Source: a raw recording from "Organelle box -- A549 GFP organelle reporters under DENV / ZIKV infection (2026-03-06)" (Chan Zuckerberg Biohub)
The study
Live A549 human lung adenocarcinoma cells, each well carrying one GFP-tagged organelle marker, were imaged in 3D every 6 hours on a spinning-disk confocal under four conditions: two uninfected replicate wells, Dengue virus and Zika virus. The collection lets organelle markers be compared across these conditions.

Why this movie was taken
It is one field of an uninfected control well (A3), one of 17 uninfected fields with this marker; it was not chosen for what it shows. Left panel: GFP-tagged VPS35, a marker for retromer / endosomes, as a maximum projection that may not span the cells' whole depth, reduced in size, gamma 0.7, brightest parts may saturate. Right panel: label-free phase of the same field, one plane. Scale 0.353 µm per pixel. Four frames, at 0, 6, 12 and 18 h after the first frame; filming began a few hours after virus was added to the infected wells. Cells can move, divide or detach unseen between frames. Contrast is fixed; bleaching, drift and focus are not corrected. No nuclear or infection channel is shown.

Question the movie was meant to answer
Without virus, how do the VPS35-GFP signal and the cells' shape, number and arrangement compare across the four time points?

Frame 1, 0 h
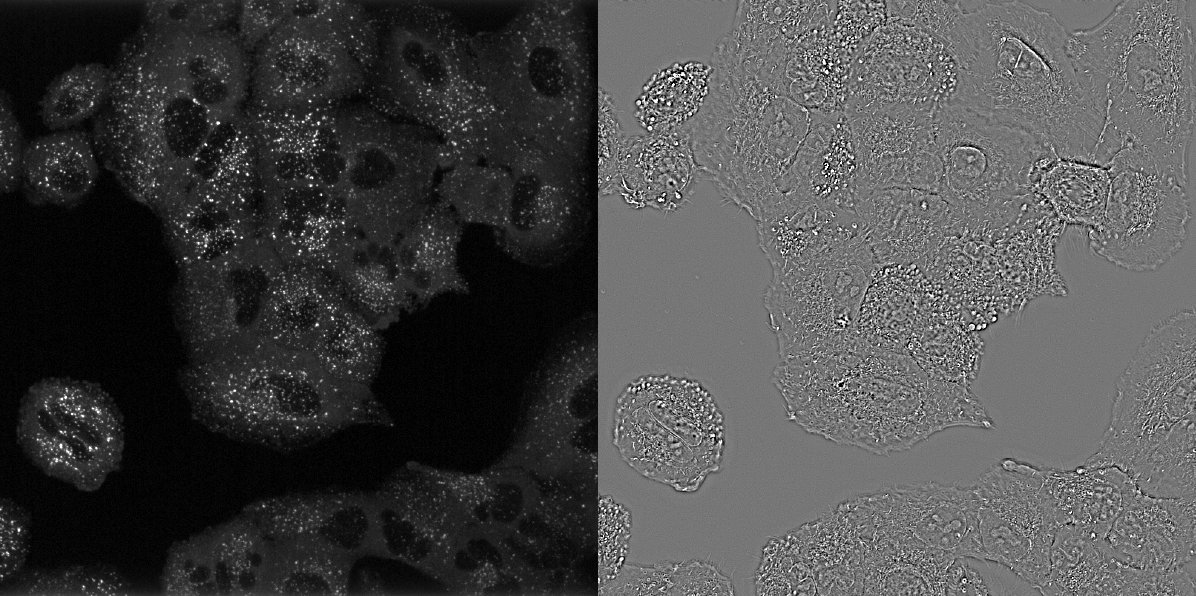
These A549 cells, an epithelial line from human lung adenocarcinoma, sort endosomal cargo without virus present. VPS35 is part of retromer's core, which other work shows is recruited to endosomes by Rab7a and sorting nexin 3 [PMC6031384]. There it sends receptors back to the Golgi or plasma membrane; cells lacking retromer lose some of them, such as GLUT1, to lysosomes [PMC4110399]. VPS35-GFP therefore reports both membrane-bound retromer and a soluble pool. This well gives the baseline for judging whether Dengue or Zika changes that system, and for how much comes simply from growth and time in culture.

At the start, both pools are visible: discrete puncta, probably endosomes, stand above a dim cytosolic haze, while nuclei exclude the tag. Many cells concentrate puncta beside the nucleus, consistent with endosomes gathering near the microtubule-organizing centre; flatter cells scatter them more widely. Puncta number and brightness differ between neighbours, perhaps reflecting expression level or cell thickness. A compact, sharp-edged cell at the central island's right border has almost no bright puncta and no clear nuclear void. It may be rounding for division, or simply be thick, with cytoplasm over its nucleus.

The cells form cohesive islands with about a quarter of the substrate still bare, and thin, ruffled or pointed margins where they could spread. A few cells sit apart and rounder. One isolated cell holds long dark voids flanked by bright puncta. In phase these lie within smooth outlines pressed side by side, like intact nuclear envelopes, so it is probably an interphase cell with two nuclei or one deeply folded nucleus; condensed chromosomes would have no such outline.

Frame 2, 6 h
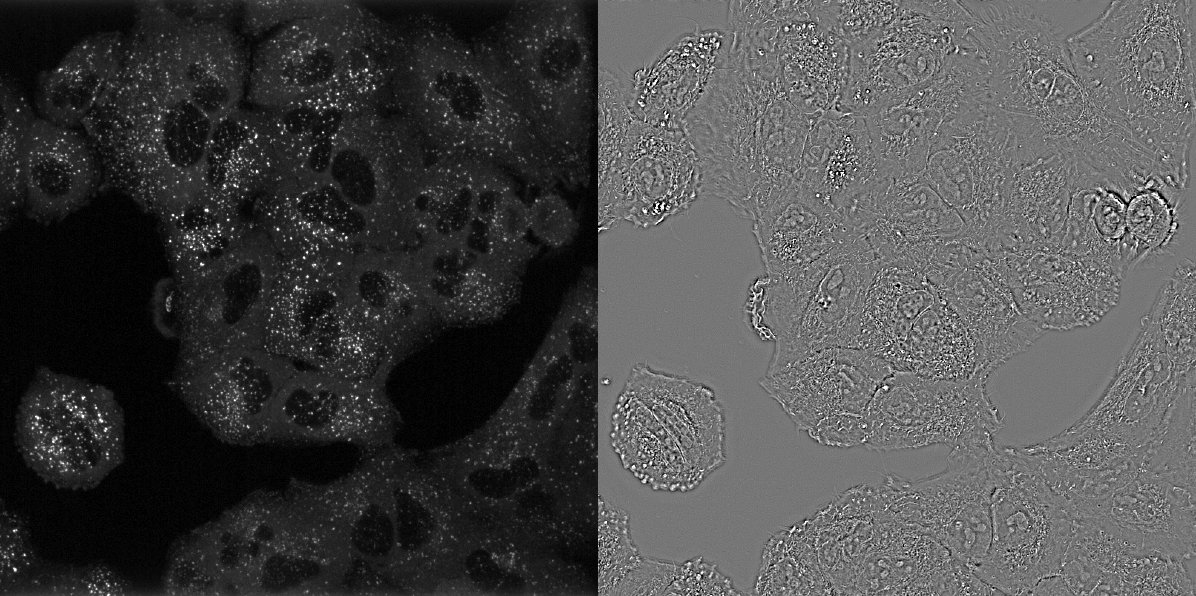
The A549 cells have spread and joined their islands: the central island's lower tip now touches the island below, and bare substrate falls from about 24% to 16% of the field. Many margins that were pointed or ruffled are now smooth arcs, probably because lamellipodia advanced and cell-cell contacts then put the edge under tension.

Proliferation probably contributes. The single large cell at the island's lower end, which had one nucleus, is replaced by two flat cells with a nucleus each and a clear boundary between them, most simply explained by a division between frames. Two small round cells pressed together at the right border also look like daughters that have not yet respread. The compact cell seen there at 0 h could be their mother, but so could its flat neighbour. A flat cell just beside the pair contains several small, closely packed nuclear voids, so it may be multinucleated or have a lobed nucleus.

Retromer keeps its balance through this: VPS35 remains in puncta clustered beside nuclei or scattered, over a similar haze, with about as many puncta per cell area as before. The round pair is the exception, with mostly diffuse signal and very few bright puncta; cell-cycle state or a projection missing part of taller cells could explain that.

The isolated cell has pushed out a thin lamella on one side but stays compact and undivided. Its paired nuclear outlines persist, as expected of two nuclei or a deep fold.

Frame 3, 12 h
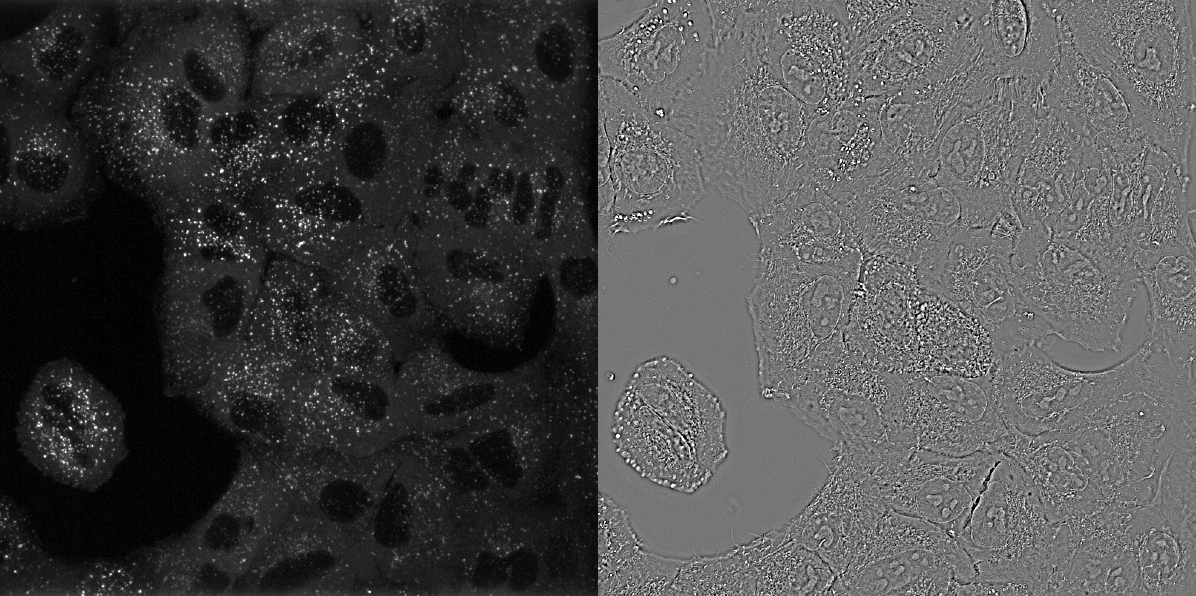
The A549 cells are turning separate islands into a nearly continuous sheet. The central island's lower front has fused broadly with the sheet below, and the gap on its right has shrunk about fivefold to a crescent of roughly 500 µm²; the wide space on the left persists. Bare substrate is down to about a tenth of the field. Spreading and migration into free substrate, with some proliferation, would explain this. Cell-cell adhesion is incomplete, as a narrow cleft separates two neighbours in the lower sheet.

The small round pair is gone, and flat cells fill that area. Two elongated nuclei now stand where the pair was, which fits daughters respreading after division, though detachment remains possible. The smaller nuclear voids packed beside them were already there at 6 h, so they are not the daughters' nuclei. Phase shows membrane-like outlines and nucleoli in this row, so these are nuclei or nuclear lobes rather than vacuoles. The two central neighbours remain compact and granular, as at earlier times, with puncta overlying their nuclei, perhaps because they stay thick within the crowded island.

Retromer shows no field-wide shift: VPS35 stays punctate over a cytosolic haze, puncta per cell area is unchanged, and bright and dim cells persist side by side. Closing the sheet therefore does not visibly redistribute it.

The isolated cell keeps its paired nuclear outlines and has not divided.

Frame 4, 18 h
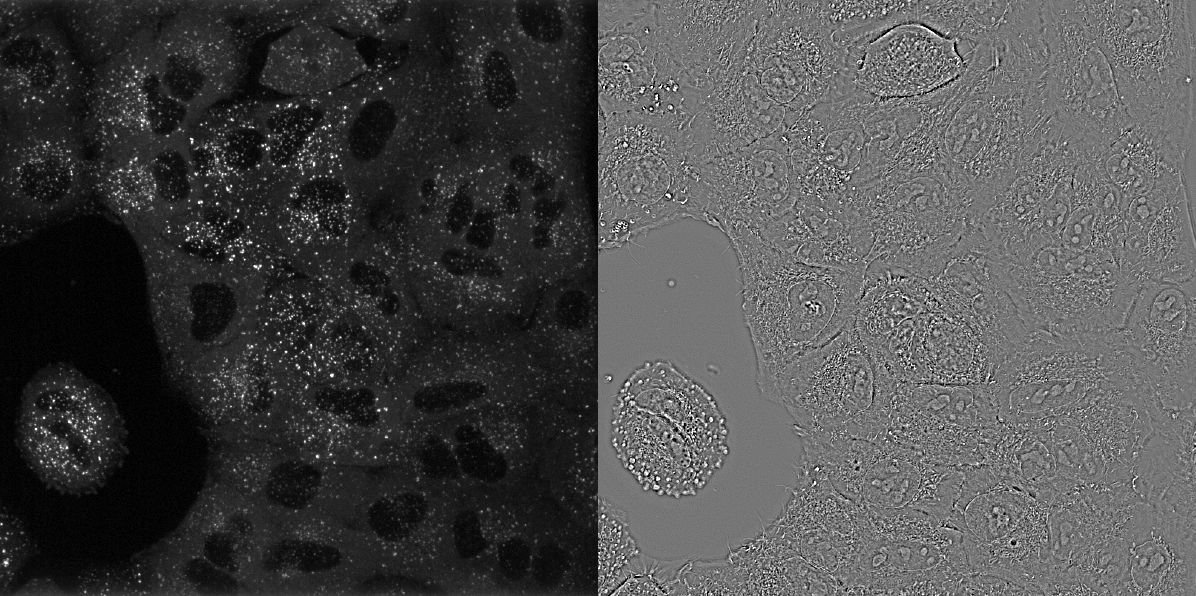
The A549 sheet is now almost closed, with about 9% of the substrate still bare. The crescent gap on the right has filled and the cleft between the two lower neighbours has sealed. Cells bordering the remaining left-hand space have also crept outward, narrowing it by about a tenth with a smooth front. Spreading and rearrangement probably account for most of this.

Proliferation continues too. At the upper front, where one spread cell with a single nucleus bordered the space at 12 h, two cells now lie side by side, each with a nucleus and a distinct boundary between them. A division between frames is the simplest explanation, though mitosis itself was not caught. Each of the two cells has its own VPS35 cluster beside its nucleus, one of them especially compact, so both endosome populations are already gathered in the usual juxtanuclear place.

At the top of the sheet, one cell has drawn in from its neighbours, opening thin gaps at its sides. It has lost most of its bright VPS35 puncta since 12 h, keeps a similar haze, and no longer shows a clear nuclear void or nucleoli. Mitotic rounding could explain this, because nuclear-envelope breakdown lets cytosolic protein enter the nuclear space, but a thickened cell with cytoplasm over its nucleus would look similar.

Retromer otherwise keeps its pattern, without a field-wide shift. The isolated cell remains compact and undivided, its rim now more scalloped and its two nuclear outlines still visible, so it may be abnormal or poorly adherent.

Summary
Uninfected A549 cells keep sorting endosomal cargo while building an epithelial sheet. VPS35, part of retromer's core, is recruited from the cytosol to endosomes; other work shows that retromer returns receptors to the Golgi or plasma membrane [PMC4110399]. VPS35-GFP shows both pools as puncta over a haze that is largely excluded from nuclei.

At 0 h, cohesive islands had free, partly ruffled or pointed margins. By 6 h, the central island touched the one below, and many margins had become smooth arcs. By 12 h, the islands had fused broadly, leaving a crescent gap and one larger space. By 18 h, the crescent had closed and the larger space had narrowed. Spreading and rearrangement probably drove most of this. Proliferation contributed: one cell with a single nucleus was replaced by two adjoining cells at the island's lower end by 6 h and again at the upper front by 18 h, and the round pair at 6 h resembles new daughters.

After the later replacement, each cell had its own juxtanuclear cluster of puncta. Another cell had drawn in from its neighbours at 18 h and lost most of its bright puncta, possibly entering mitosis. Retromer's overall punctate pattern persisted.

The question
The movie answers this largely. All four frames show VPS35 in puncta over cytosolic haze, with marked differences between cells. Measured per covered area, puncta stay at about 76-82 per 1,000 µm² and the typical haze changes by under a tenth, so there is no field-wide redistribution. Smaller or offsetting changes remain open, because flattening, focus and bleaching also affect brightness.

The arrangement answer is clear: bare substrate falls from about 24% to 16%, 10% and 9% of the field as separate islands touch, fuse and form a nearly closed sheet. Many cells become flatter, with smoother free edges. Cell number probably rises, given two likely divisions between frames, but lobed or multiple nuclei, cells over one another and movement across the field's edge prevent a reliable count. Two other uninfected fields, one from the second control well, close their gaps similarly. In one of them bright puncta became about a third more frequent over 18 h, so drift of that size needs no virus. None of this tests a viral effect.

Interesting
1. Clustered nuclei. Several small, closely packed voids occupy the sheet's right side at 6, 12 and 18 h. They stood beside the round pair at 6 h, so they are not simply its daughters' nuclei. Outlines and nucleoli in phase make vacuoles unlikely. Confidence that they are nuclei or lobes is good; that one cell is multinucleated, low. DNA, lamin and membrane stains would distinguish these from crowded cells.

2. The isolated cell. It stays compact for 18 h, gaining only about 15% in area. From 0 h, phase shows smooth nuclear outlines side by side, so two nuclei, perhaps after failed cytokinesis, or one deeply folded nucleus fit better than mitotic arrest. Persistence is certain; cause is not. DNA, lamin and tubulin staining would test it.

3. Few bright puncta in compact cells. The compact cell at 0 h, the 6 h pair and the drawn-in cell at 18 h have about 0-8 bright puncta per 1,000 µm², against 18-19 across the field. Retromer might leave endosomes around mitosis, endosomes might become smaller or dispersed, or puncta might lie outside the projection. Confidence in the loss is good; in a mitotic cause, low. Full-depth imaging every few minutes with DNA and Rab7 markers would separate these possibilities.

